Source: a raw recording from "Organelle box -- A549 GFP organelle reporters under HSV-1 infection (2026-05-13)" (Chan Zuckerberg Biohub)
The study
Live A549 human lung adenocarcinoma cells, each well carrying one GFP-tagged organelle marker, are left uninfected or given mCherry-tagged herpes simplex virus 1 (HSV-1) at MOI 3 and imaged on a spinning-disk confocal.

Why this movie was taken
It is one of 16 infected fields with this marker; 9 uninfected fields come from well D4. Nobody chose it for what it shows. Four panels show one field: top left, GFP-tagged EEA1 (early endosomes), a maximum projection that may not span the cells' whole depth; top right, label-free phase, one plane; bottom left, the virus's mCherry, which fills infected cells, one plane; bottom right, Hoechst (DNA), one plane. There are 8 frames, every 3 h from 0 to 21 h after virus was added, at 0.352 µm per pixel in the original caption. Cells can move, divide or detach unseen between frames. Fluorescence is reduced in size and shown at fixed contrast with gamma 0.7, and the brightest parts can saturate. Bleaching, drift and focus are not corrected. Fields of one well may overlap and are not independent replicates.

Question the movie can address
Over 21 h after virus is added, what happens, if anything, to the EEA1 signal, cell shape, mCherry and Hoechst-stained nuclei, and when?

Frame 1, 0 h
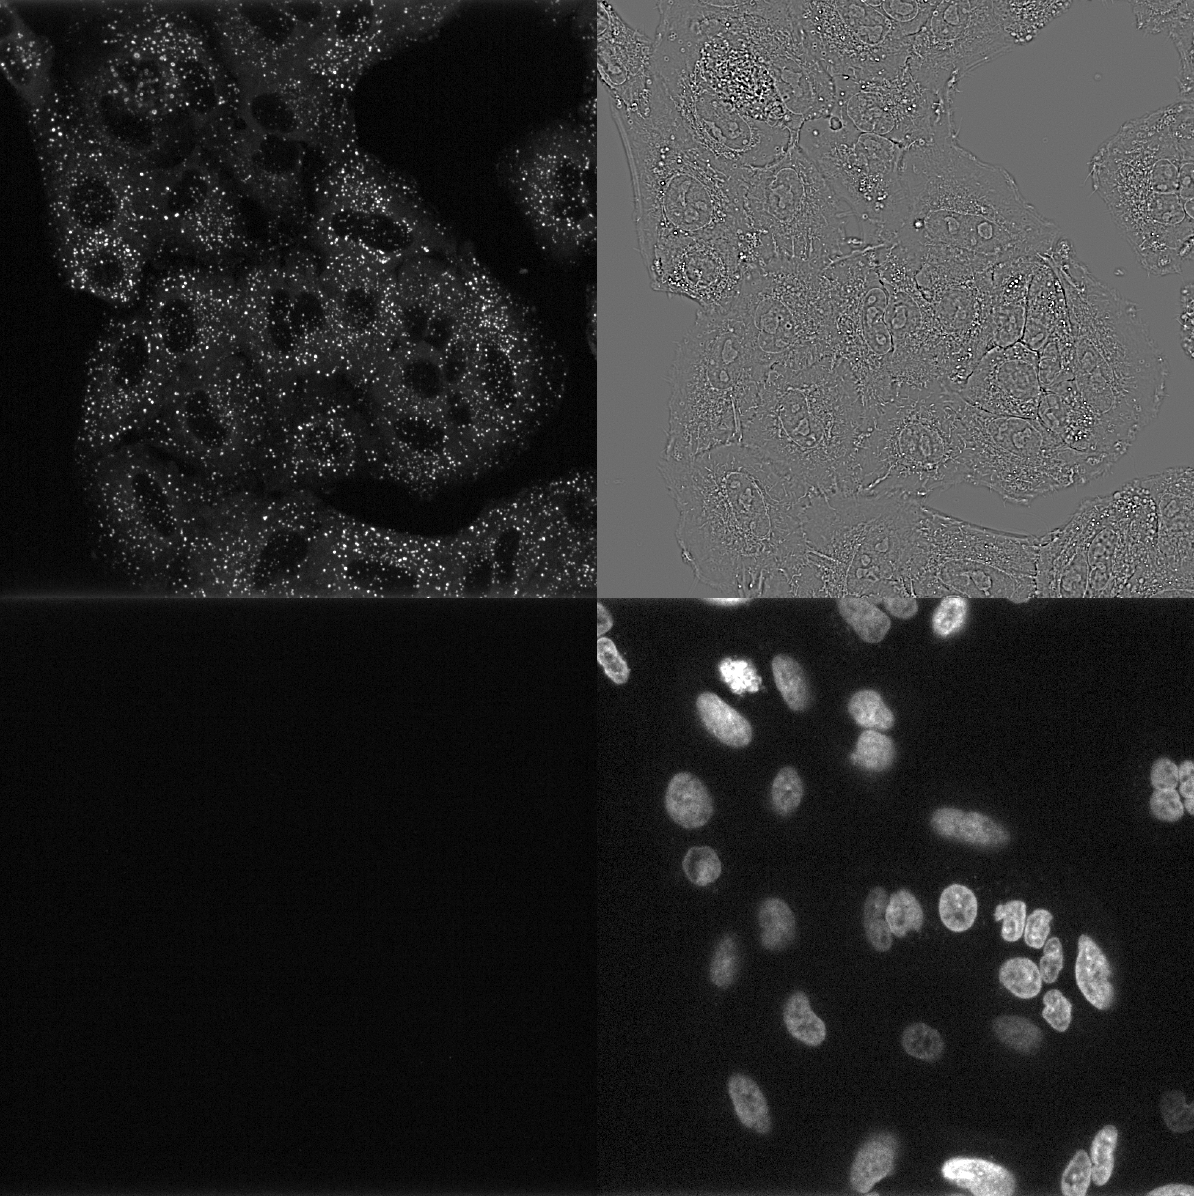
A549 cells, derived from lung epithelium, grow here as flat, cohesive islands, and their early endosomes look as numerous as those of the uninfected wells when the virus arrives. EEA1 is a tether that binds Rab5 and the lipid PI3P on early endosomes, helping them dock and fuse as incoming cargo is sorted for recycling or degradation. The GFP-tagged protein marks many separate puncta through the cytoplasm over a faint diffuse pool, probably unbound cytosolic EEA1, and is largely excluded from nuclei.

From other work, HSV-1 enters by fusing at the plasma membrane or after endocytosis; its capsids travel along microtubules to the nucleus, where viral DNA is transcribed and replicated. New particles later acquire envelopes from trans-Golgi and endosomal membranes, so the experiment asks whether infection reshapes the early endosomes.

No cell shows mCherry above background, as expected before viral gene expression, though this cannot show whether particles have already bound or entered. Cells are well spread with visible borders, and most nuclei are smooth ovals, many with nucleoli. Clusters of small, lobed nuclei, one small nucleus that already has a dark hollow, and one very bright, clumped nucleus beside a granule-packed region, probably a dying cell, are already present, so they are baseline variation rather than late effects of this infection.

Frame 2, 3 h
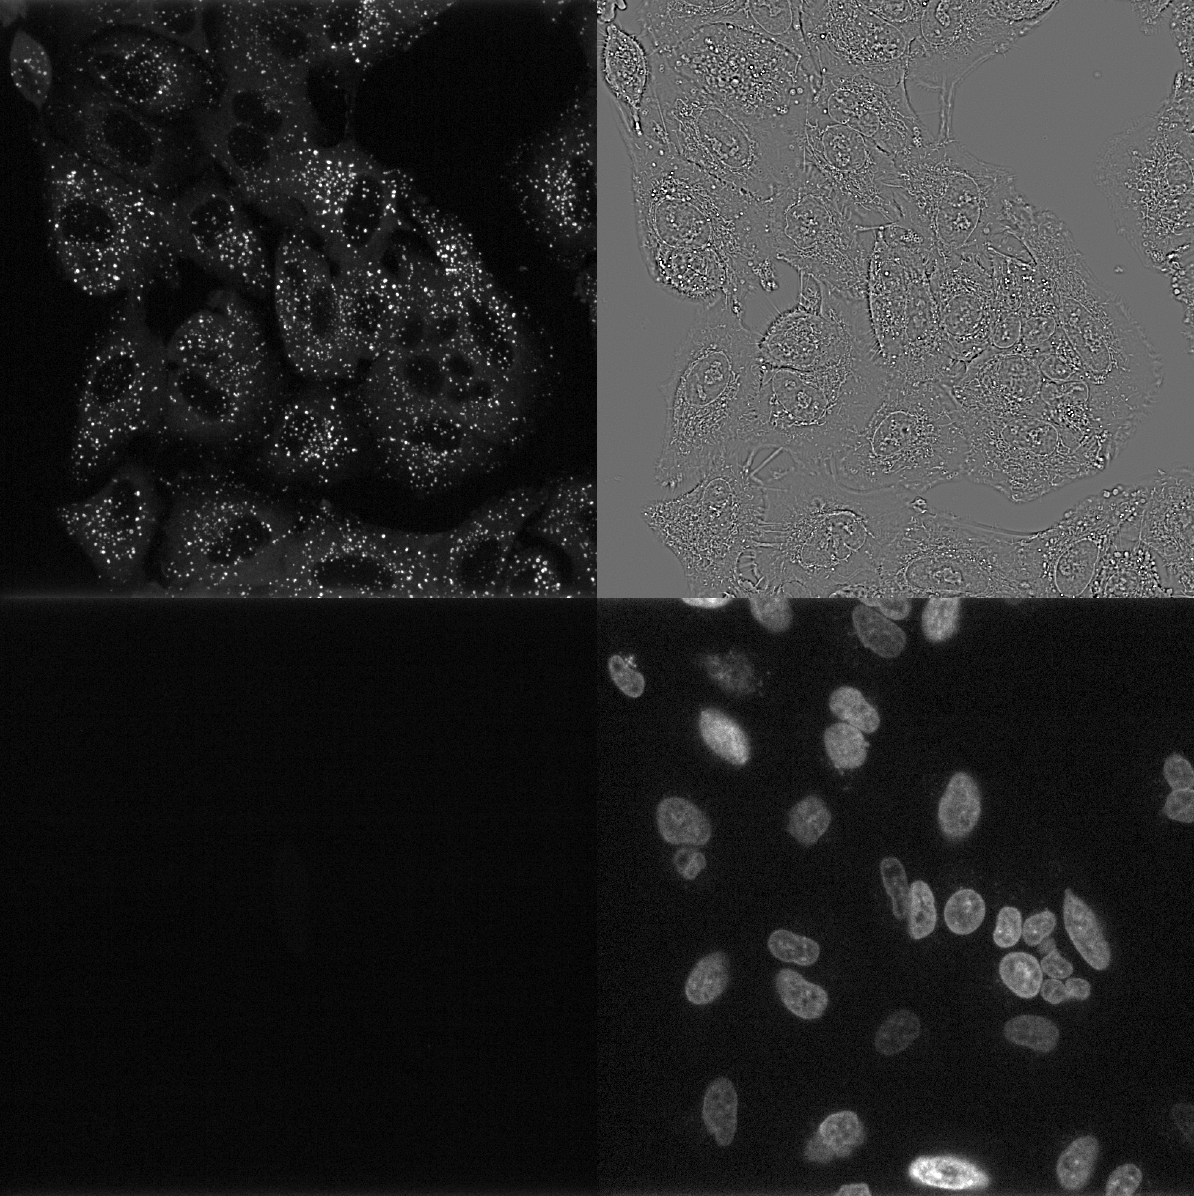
The cells are pulling in and loosening their contacts, and their early endosomes are coarsening, before virus-driven mCherry is widespread. The cells' footprint falls from about 69% to 60% of the field, opening gaps and leaving thin strands, probably retraction fibres, where they were spread; uninfected wells stay spread over the same interval. This argues against imaging stress alone, though with one infected well the inoculum's handling cannot be separated from infection itself. EEA1 marks slightly fewer but larger, brighter puncta, often crowded around the nucleus, a shift the uninfected cells do not show. Endosome fusion or clustering, or dynein-driven inward transport, could produce this, but so could thicker cells stacking puncta in the projection.

One elongated cell near the island's centre carries mCherry just above background, the first detectable viral gene expression here.

Most nuclei keep smooth outlines and visible nucleoli. Hoechst is dimmer than at 0 h, as in uninfected wells though more strongly, so its brightness is a poor readout. The bright clumped nucleus is gone; a dim, speckled one lies in its place, perhaps its remains or the neighbouring nucleus out of focus.

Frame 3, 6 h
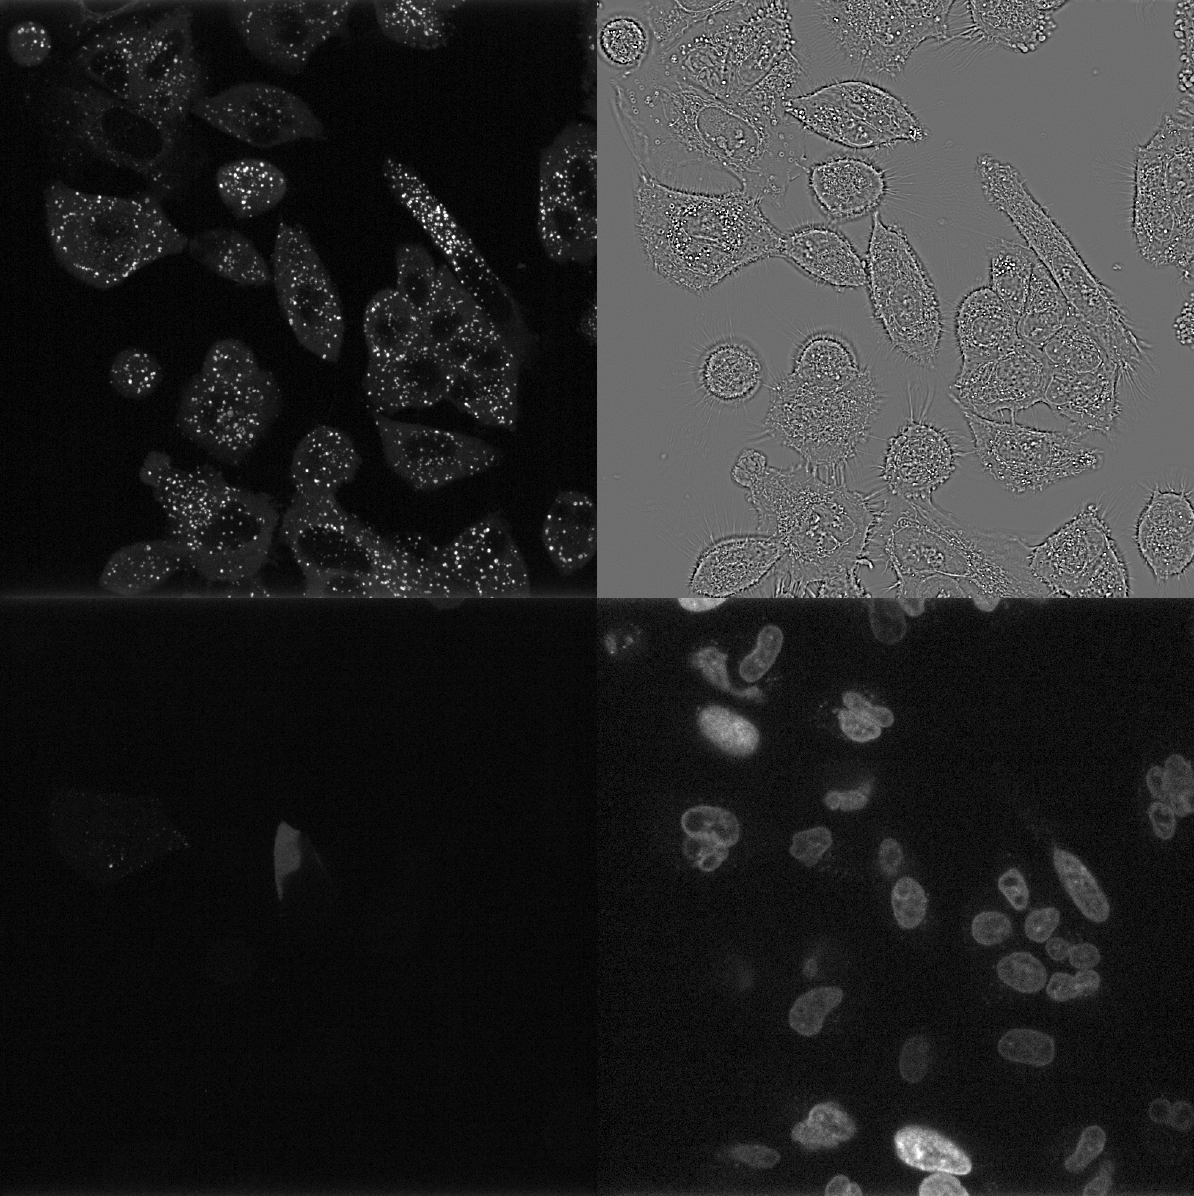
The cells are now contracting strongly and pulling apart, and infection, or something delivered with the virus, is the likely cause. The footprint has shrunk from about 69% to 41% of the field since 0 h, whereas uninfected cells hold or gain area by 6 h. The island has broken into single cells and small groups, with fine fibres radiating from contracted bodies to their former edges. Lost adhesion plus actomyosin contraction probably drives this; HSV-1 ICP0 can also dismantle microtubules in other cells (PMC2882321). Most contracted cells lack detectable mCherry, so the reporter may lag behind the first viral effects.

Near the island's centre a narrow cell, probably the faint elongated one of 3 h, is clearly positive, ending sharply against its neighbour. A broad cell to its left has faint, partly punctate mCherry. It encloses two touching nuclei where two adjoining cells lay at 3 h, so they have probably fused, although overlap is possible. Both nuclei have Hoechst-poor hollows; the larger was filled at 3 h, consistent with new viral replication compartments displacing chromatin, but the smaller already had hollows at 0 h.

EEA1 still marks discrete bright puncta, so early endosomes persist. Their crowding in rounded cells may partly reflect thickness; in one spindle cell they pack into the arm beyond the nucleus.

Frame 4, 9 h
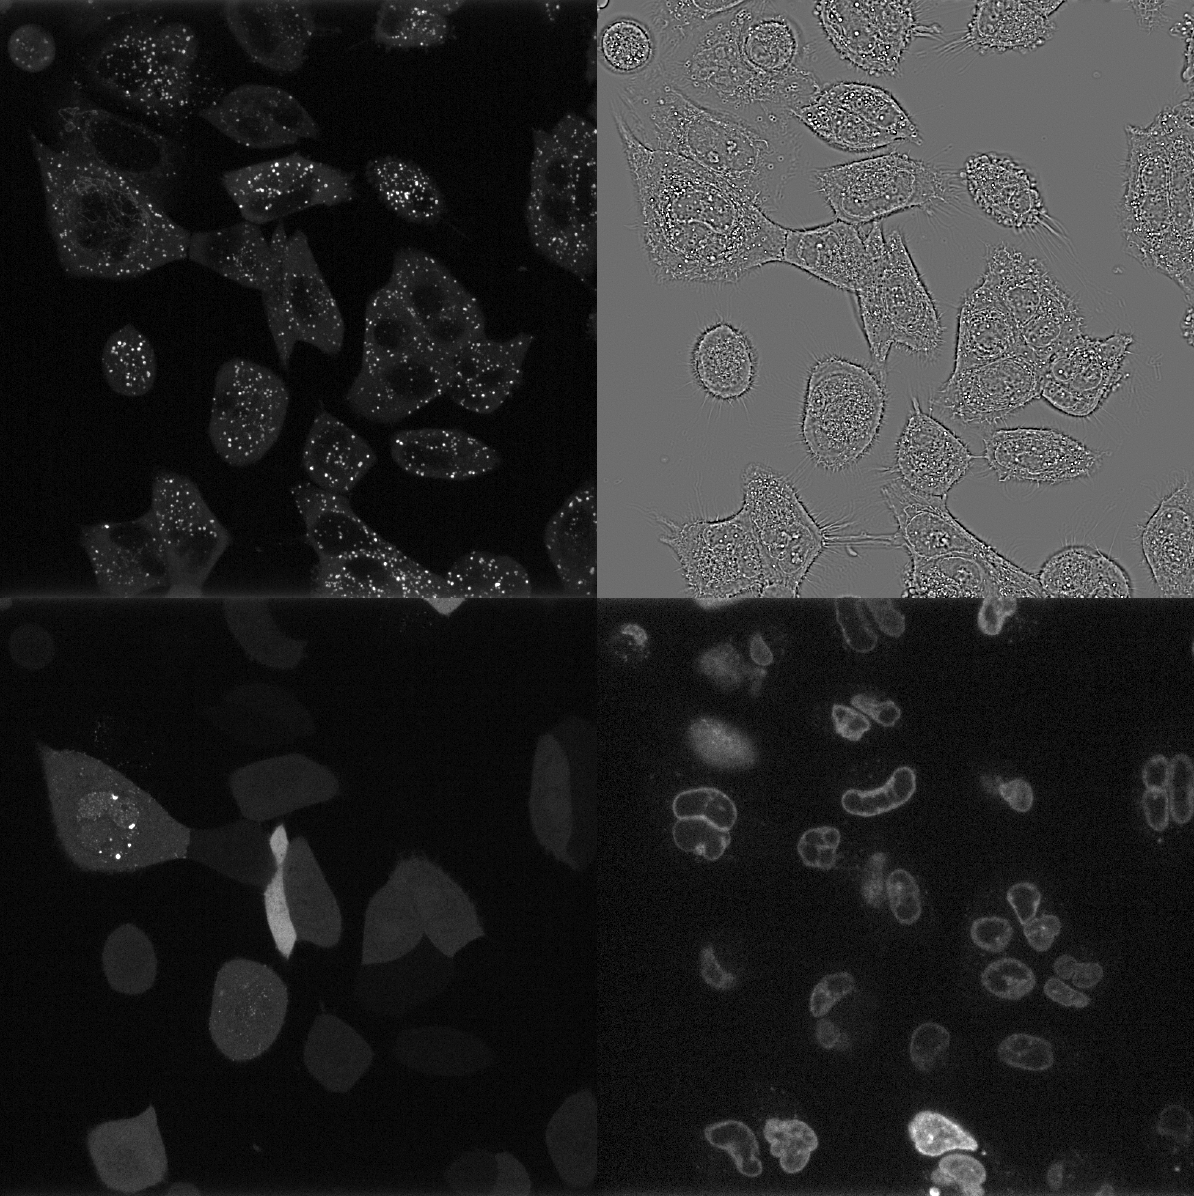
Viral gene expression has spread through most of the island between 6 and 9 h, and nuclei are being remodelled with it. mCherry now fills many cells at very different levels, probably reflecting differences in viral dose and in when expression began. The narrow early cell remains among the brightest. The broad cell to its left has gained diffuse mCherry, a mottled patch over one nucleus and intense foci nearby, which could be viral assemblies or reporter aggregates.

About half of nuclei now have Hoechst-poor interiors with DNA at their rims, against roughly one in seven in uninfected wells. The long nucleus of the cell above the island's centre is strikingly hollow, and weakly mCherry-positive cells are affected too. This strengthens the case for replication compartments pushing host chromatin outward, which from other work enlarge from about 4 to 8 h depending on cell type (PMC6832731).

A faintly positive round cell and the spread cell beneath it have become one oval body with even mCherry and two nuclei, so they have probably fused.

Bright EEA1 puncta start to thin out, most clearly in the broad cell. Thread-like perinuclear EEA1 appears there, in its upper neighbour and in a lower-left cell, perhaps tubulated endosomes.

Several rounded cells elongate or flatten, yet the island does not regain its lost area.

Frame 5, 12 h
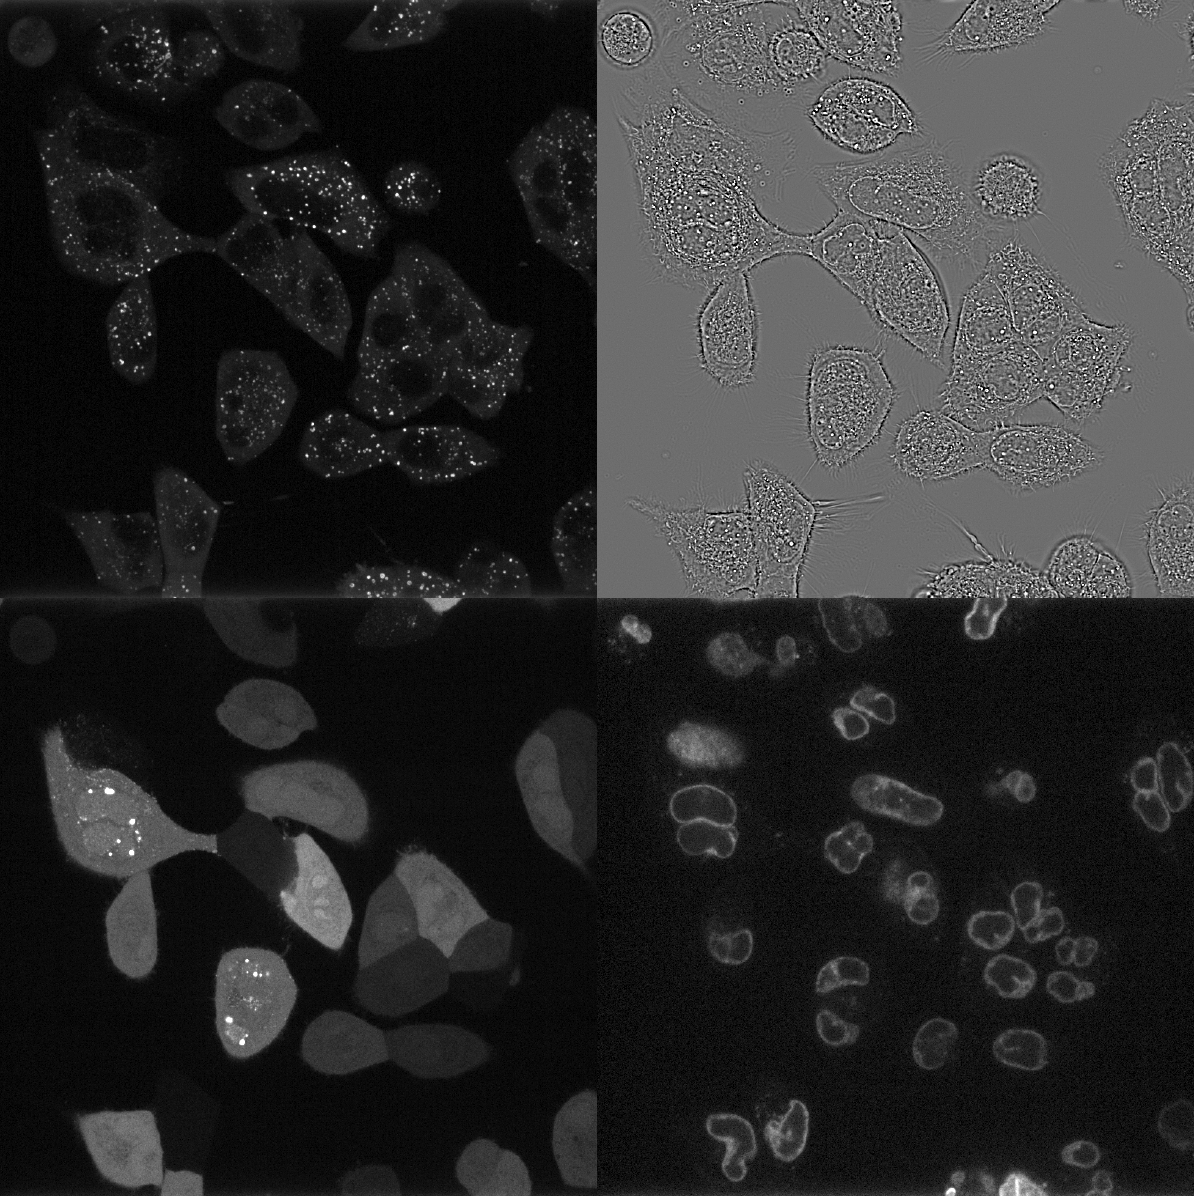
Viral gene expression is still accelerating: most positive cells gain mCherry two- to threefold between 9 and 12 h, while neighbours in the same island differ several-fold across sharp borders, so their cytoplasms are not freely mixing. The reporter also enters nuclei, standing out slightly above the cytoplasm in several cells.

Nuclear remodelling keeps pace: about 70% of nuclei are now hollow and rimmed, up from half at 9 h, while almost none are in uninfected wells. The long nucleus above the island's centre looks more textured than at 9 h, probably because the cell has spread and a different level is in focus.

The oval cell repeats the broad cell's course, its fine mCherry specks of 9 h giving way to large, intense foci. That suggests growth or coalescence of viral assemblies or reporter aggregates. The narrow early cell is no longer distinct; its neighbour is now bright throughout. Fusion would explain this, but so would detachment or overlap plus new expression.

Bright EEA1 puncta fall by about half in the oval cell, while the large cell above keeps many. The broad cell's thread-like network has faded, so that rearrangement was transient or left view.

Several infected cells respread or regain contacts while a small cell without detectable mCherry rounds up, so shape does not follow reporter level cell by cell.

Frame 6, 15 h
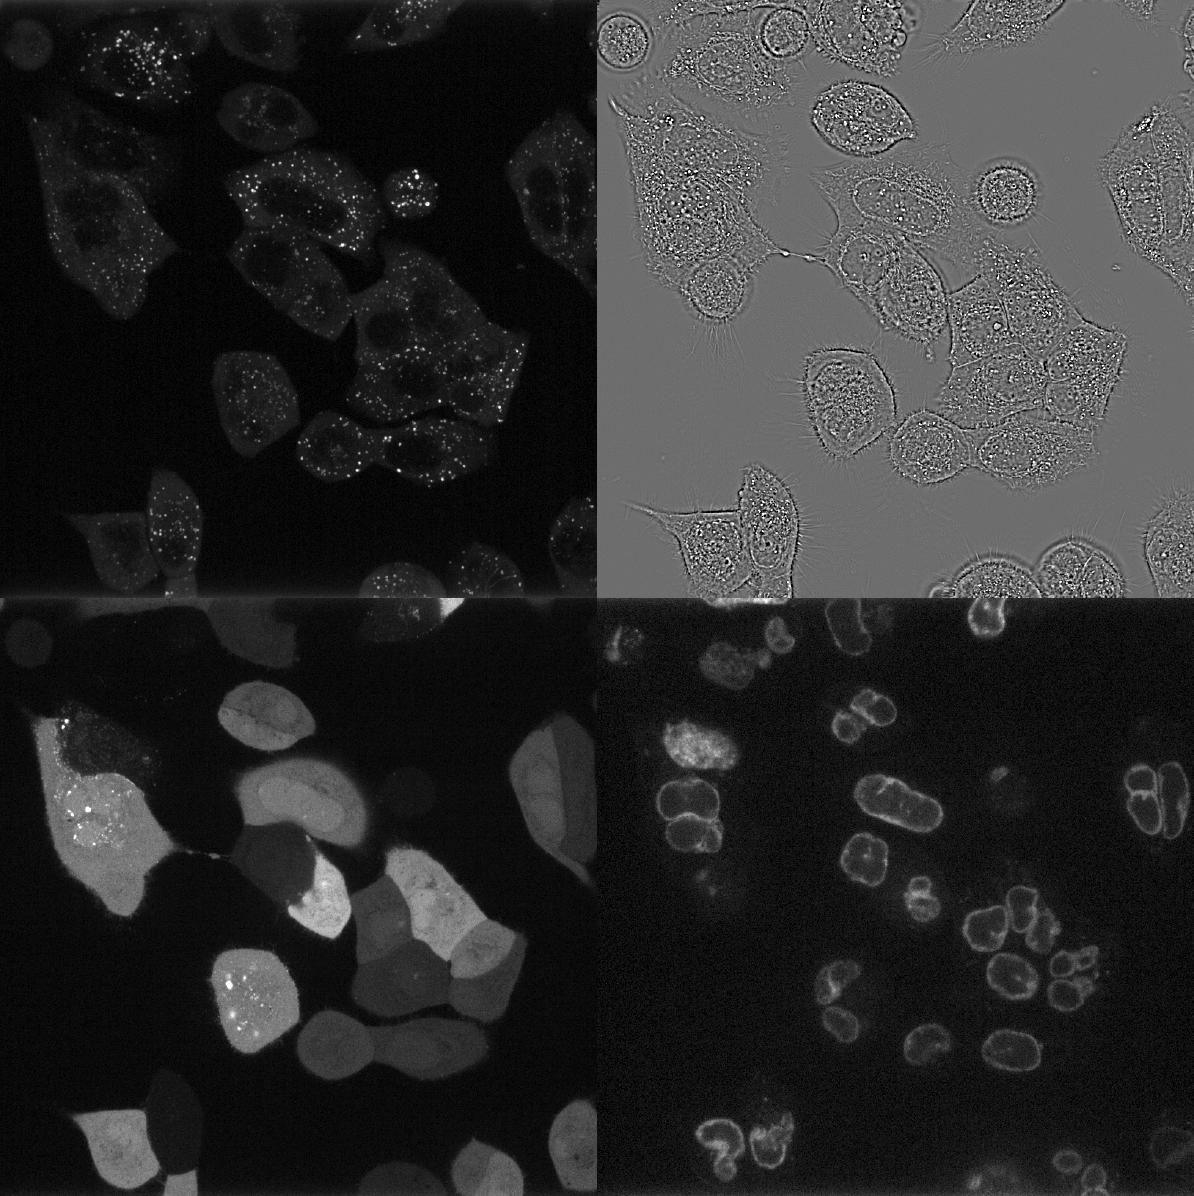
Viral expression is still rising in most cells, while the fraction of hollow nuclei has levelled off after its rise to 12 h. The weakly positive cell just below the large cell shows compartments apparently merging: its nucleus, split into several hollow lobes at 9 and 12 h, is now one rounded, rimmed space, as expected if separate replication compartments coalesce (PMC6832731). In the large cell above the island's centre the long nucleus is clearly hollow again, as at 9 h, and mCherry is richer in the nucleus than the cytoplasm. Beside the broad cell, a neighbour with specks and only faint diffuse mCherry keeps a filled, mottled nucleus, supporting replication compartments as the cause, although other weakly positive cells have rims.

The small cell below the broad cell now adjoins it with no clear mCherry border. Phase still shows its rounded outline, so overlap at similar brightness fits as well as fusion. The broad cell's arm has thinned to a beaded tether.

EEA1 puncta are dimmer and finer in the broad and oval cells, and bright-punctum signal starts to fall in the large cell. A cell at the lower edge shows curved EEA1 threads, perhaps tubulated endosomes. The intense mCherry foci are now smaller in the broad cell, so the steady growth I suggested at 12 h does not hold.

